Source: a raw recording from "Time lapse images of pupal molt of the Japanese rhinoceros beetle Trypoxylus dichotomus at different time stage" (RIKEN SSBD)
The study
The authors ask how the horn primordium, a folded epithelial sheet under the larval head capsule, becomes the pupal horn. Larvae were bought commercially, kept singly in rotted wood flake at 10-15 C, and moved to 25 C to resume development.

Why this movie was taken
It records the larva-to-pupa molt of one living, untreated animal (male sex inferred from anatomy), lying on dark substrate with its head toward the upper right. These are ordinary reflected-light colour photographs with no stain or fluorescence; cells are not resolved. There are five selected, unevenly spaced frames: -15, 0, 3, 25 and 100 min, from file names; 0 is inferred to be the start of the molt. Change between frames therefore does not show speed, and events between them are unseen. One animal and a fixed camera are inferred from the matching background. The original interval, pixel size and imaging temperature are unknown. Images were trimmed slightly at the edges; some highlights are saturated.

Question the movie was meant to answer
How does the external form of the animal, including its head region, compare before, during and after the pupal molt?

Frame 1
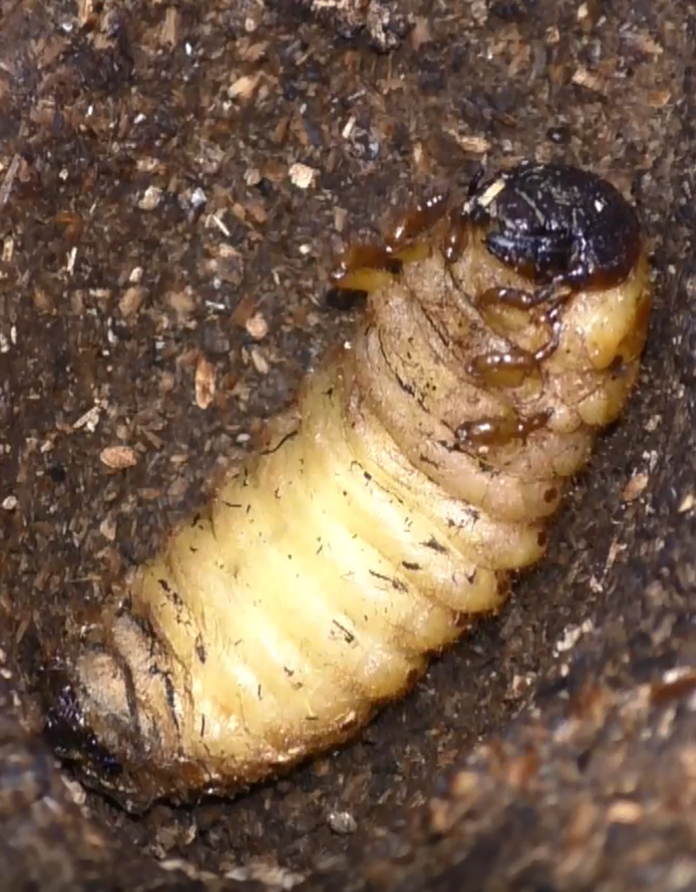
This animal is a late prepupa: a pupa nearly ready to emerge, still enclosed in its last larval cuticle. It lies with its legs and underside in view, and neither the head capsule nor the body wall has visibly split. The hard, dark larval head capsule still covers the head, so the horn primordium is hidden. The thoracic cuticle is slack and creased around the short amber legs, and the hind end is wrinkled and dark. This fits a larval skin that has already separated from the epidermis (apolysis), although the gap itself cannot be seen. The abdomen is plump and pale yellow, probably because fat body and haemolymph show through thin cuticle.

In insects generally, ecdysteroids acting as juvenile hormone falls make the epidermis detach, grow and secrete pupal cuticle beneath the old one. In this beetle, the male's head epidermis grows into a densely furrowed sheet, packed under a capsule that cannot expand. At ecdysis, abdominal contraction is thought to drive haemolymph forward, splitting the old cuticle and inflating the folds. The series asks how external form, especially of the head, changes across that event, and so whether a horn can appear by unfolding tissue already made.

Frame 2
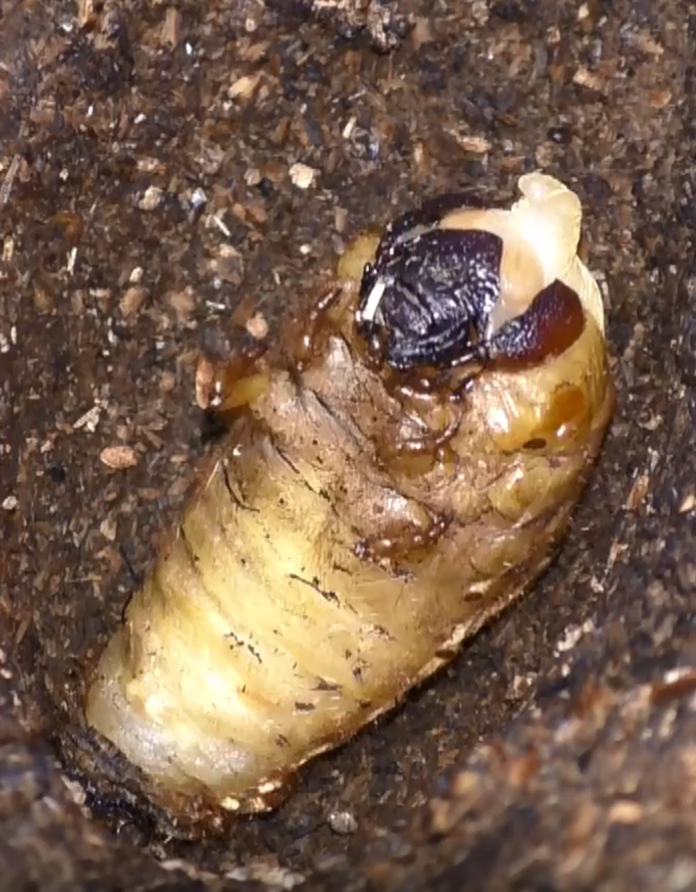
At 0 min, the start of the molt, the animal has begun ecdysis: its larval head capsule has opened into a central frontal plate flanked by dark side pieces, and soft pupal tissue bulges through and beyond the gaps. The clean edges suggest separation along ecdysial lines, thin seams where moulting fluid leaves little cuticle to break, rather than random fracture. The skin is already sliding off: the capsule and larval legs lie about a quarter of a body length nearer the hind end than 15 min before.

The smooth, peach-coloured domes beneath the plates belong to the new head and are probably the horn primordium, whose broad cap is known to overhang on both sides (PMC7806817); it is still packed against the capsule, so head-horn unfolding is not yet shown. The whiter lobe beyond them sits behind the head and is probably the front of the pronotum carrying the thoracic horn. Its end is already notched into two lobes and its edge is puckered by folds, so this shorter horn emerges with its fork formed. A finely ridged strip of pronotum behind one side piece shows that the thoracic skin has parted too.

The front of the body looks fuller, and the hind end is pale and translucent, perhaps because the pupal body has drawn forward inside the old skin. That fits haemolymph being pumped headward, but pressure and contractions are not visible.

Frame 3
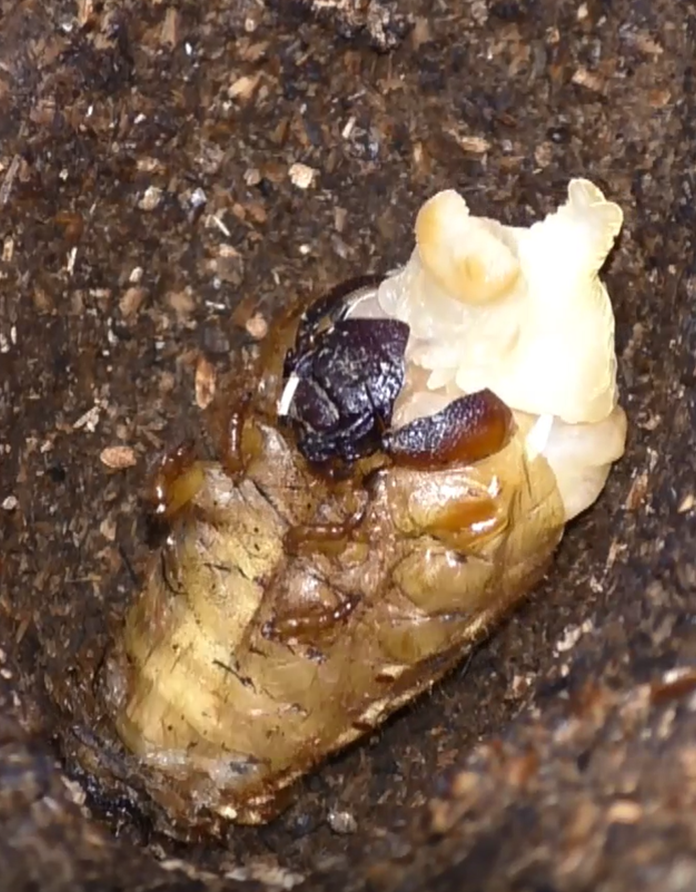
By 3 min the pupa is working its head and thorax out of the larval skin. The opened capsule plates have moved together toward the hind end, by about a fifth of a body length in 3 min, with the slackening body cuticle, while the abdomen remains enclosed. Peristaltic contractions probably drive this, pushing haemolymph forward as the old skin slides back, but neither is visible.

The rounded, peach-coloured cap on the head is probably the horn primordium, free of the capsule but still compact, so release precedes most of its expansion. Its overhanging shape fits the mushroom-like cap known from dissected primordia, beneath which the stalk lies flattened and folded (PMC7806817). The broad white sheet behind it is probably the pronotum, bearing the short thoracic horn, whose two lobes and puckered margins now stand fully exposed. The small translucent lobes near the plates may be mouthparts or antennae, and the paler lobe behind the pronotum may be a wing case.

The new cuticle is known to be soft at this stage (PMC7596553), so the folds can open; the cap is more strongly coloured than the head around it, so it need not be wholly free of pigment or tanning.

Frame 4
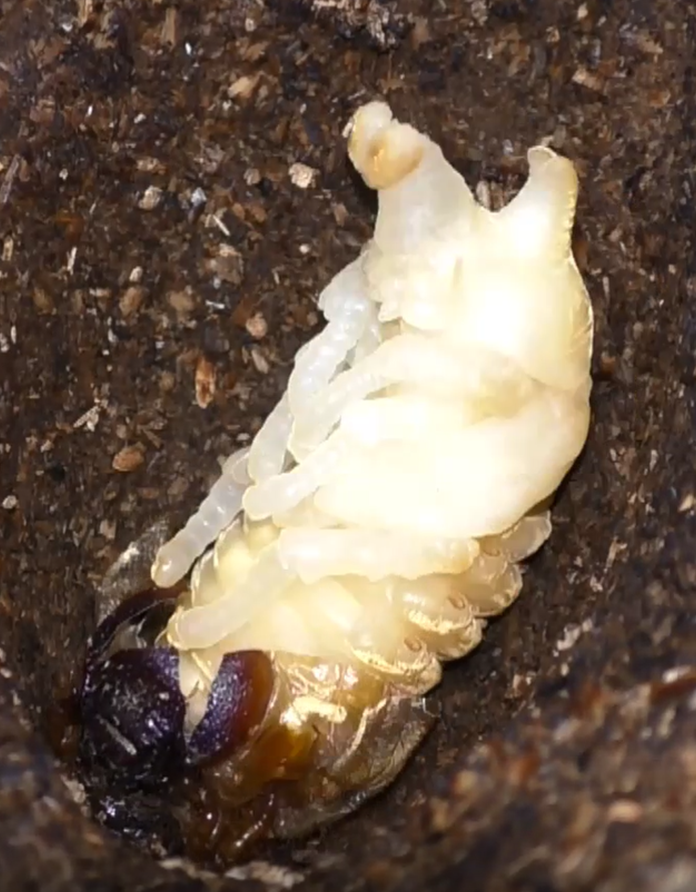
By 25 min the pupa has slid most of the way out of its larval skin and is expanding its appendages. The head horn now stands on a broad, smooth, translucent stalk that carries the peach-coloured cap outward. The cap is still small and creased, with a notch between two lobes, so the stalk has apparently unfolded well ahead of the tip. Haemolymph pressure probably opens furrows in tissue that is already made: growth by cell division would be too slow for 22 min, and other work on this species finds that unfurling needs no living cell activity (PMC7596553). The stalk region is packed very flat in the primordium and supplies most of the horn's lengthening (PMC7806817). The second, shorter projection is probably the thoracic horn, now turned nearly edge-on with one lobe behind the other, and still puckered along its rear margin.

Long, jointed pupal legs, with beaded tarsi, and broad wing cases now lie against the body. They far exceed the short larval legs, so they too were probably folded beneath the old cuticle. The capsule plates and crumpled skin have gathered around the hind abdomen, where emerging segments show probable spiracles. Folds remaining in the cap leave the horn tip with reserve to expand.

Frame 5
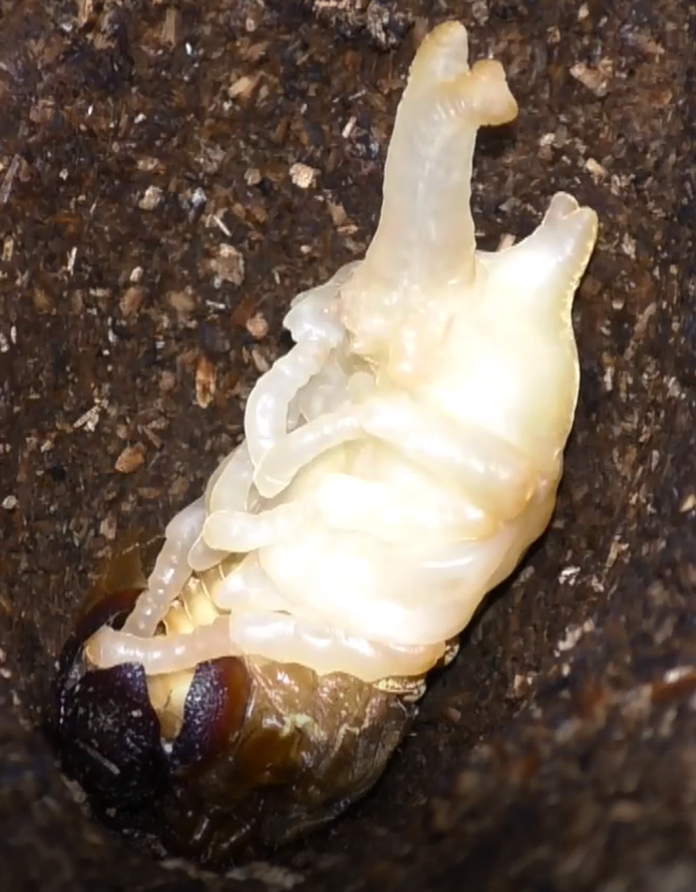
By 100 min the pupa has deployed its head horn: the compact cap has opened into a forked tip on a long, tapering stalk, with one lobe continuing the stalk and the other standing off sideways. The horn is about 1.7 times as long, in this view, as at 25 min, so stalk lengthening and tip opening both continued. Haemolymph pressure probably flattened most of the remaining furrows, though fine ridges persist at the base of the side branch, so unfolding may not be quite finished. In other work on this species, simulated inflation of the folded primordium reproduced the horn: its medial prongs arise from furrows, while the lateral prongs are already present as overhangs of the cap (PMC7806817). The 75 unseen minutes (25 to 100) hide the pace.

The thoracic horn looks slimmer and smoother, and its two lobes, present since the start of the molt, are again seen side by side; any lengthening is modest. The wing cases and hind legs now cover abdominal segments that were exposed before, and the pronotum's hind edge lies about a fifth closer to the old skin. The abdomen has therefore probably shortened or drawn back beneath the thorax, which could have driven fluid headward; posture may contribute.

The larval skin and capsule still wrap the hind end and have hardly moved since 25 min, so much of the horn's expansion comes after the skin has stopped sliding and before it is fully shed. The body remains pale, with a warmer tint on the horn tips; hardening presumably fixes this form later.

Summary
This prepupa released and inflated body parts already built beneath its larval cuticle. At -15 min the intact capsule hid the horn. At 0 min the capsule had opened into a frontal plate and side pieces, probably along ecdysial lines, exposing the peach-coloured head and, behind it, the short thoracic horn, already two-lobed. By 3 min the head and thorax were emerging, with the head horn still a compact cap. By 25 min most of the body was out, legs and wing cases were exposed, and a broad stalk carried the still-creased cap. By 100 min the head horn was forked and about 1.7 times longer than at 25 min, the thoracic horn slimmer and at most modestly longer, while the larval skin still wrapped the hind end.

Abdominal contraction probably pushes haemolymph forward, sliding the skin back and opening the furrowed epithelium while its cuticle is soft. Pressure, contractions and cells were not visible. Other work on this species shows that haemolymph forced forward by pressing the abdomen expands the primordium, and that simulated inflation reproduces the horn (PMC7806817).

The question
The movie answers this clearly for gross external form at the sampled times, and only partly for the sequence. Before the molt (-15 min) the animal has a rounded, hornless capsule, short legs and a plump abdomen. During it (0 and 3 min) the capsule opens, a two-lobed thoracic horn appears and a compact head horn emerges; at 25 min the stalk is extended but the tip is not. At 100 min the head bears a long forked horn, the thorax a shorter one, and long legs and wing cases lie along the body. The skin is still attached, so a fully shed pupa is not shown. Unfolding fits, but five frames of one animal cannot establish mechanism or pace.

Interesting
1. The head horn's stalk extends before its tip opens (3, 25 and 100 min), whereas the thoracic horn's two lobes are visible from 0 min. Cap and stalk are folded differently (PMC7806817), and fluid may reach the cap later; a stiffer tip is less likely, since cleaned primordia are easier to extend by hand at the top than at the stalk (PMC7596553). I am fairly sure of the order, unsure of the cause. Continuous imaging of marked primordia, and inflating dissected ones in steps, would test it.

2. The head horn's cap is peach-coloured while compact and weaker in colour once open, but its tips stay warmer than the stalk at 100 min. Stacked folds might concentrate a faint colour, and the cap's own cuticle may also be more pigmented. Confidence is low, since lighting and saturation affect colour. Sections and calibrated reflectance before and after inflation would help.

3. The old skin still grips the hind end at 100 min and has barely moved since 25 min, while the horn lengthens and the wing cases and hind legs cover more of the abdomen. A retained skin could brace the abdomen as it drives fluid forward. The retention is clear, the function speculative, and posture could explain the covering. Removing the skin at about 25 min, with haemolymph pressure and horn length recorded against handled controls, would test it.

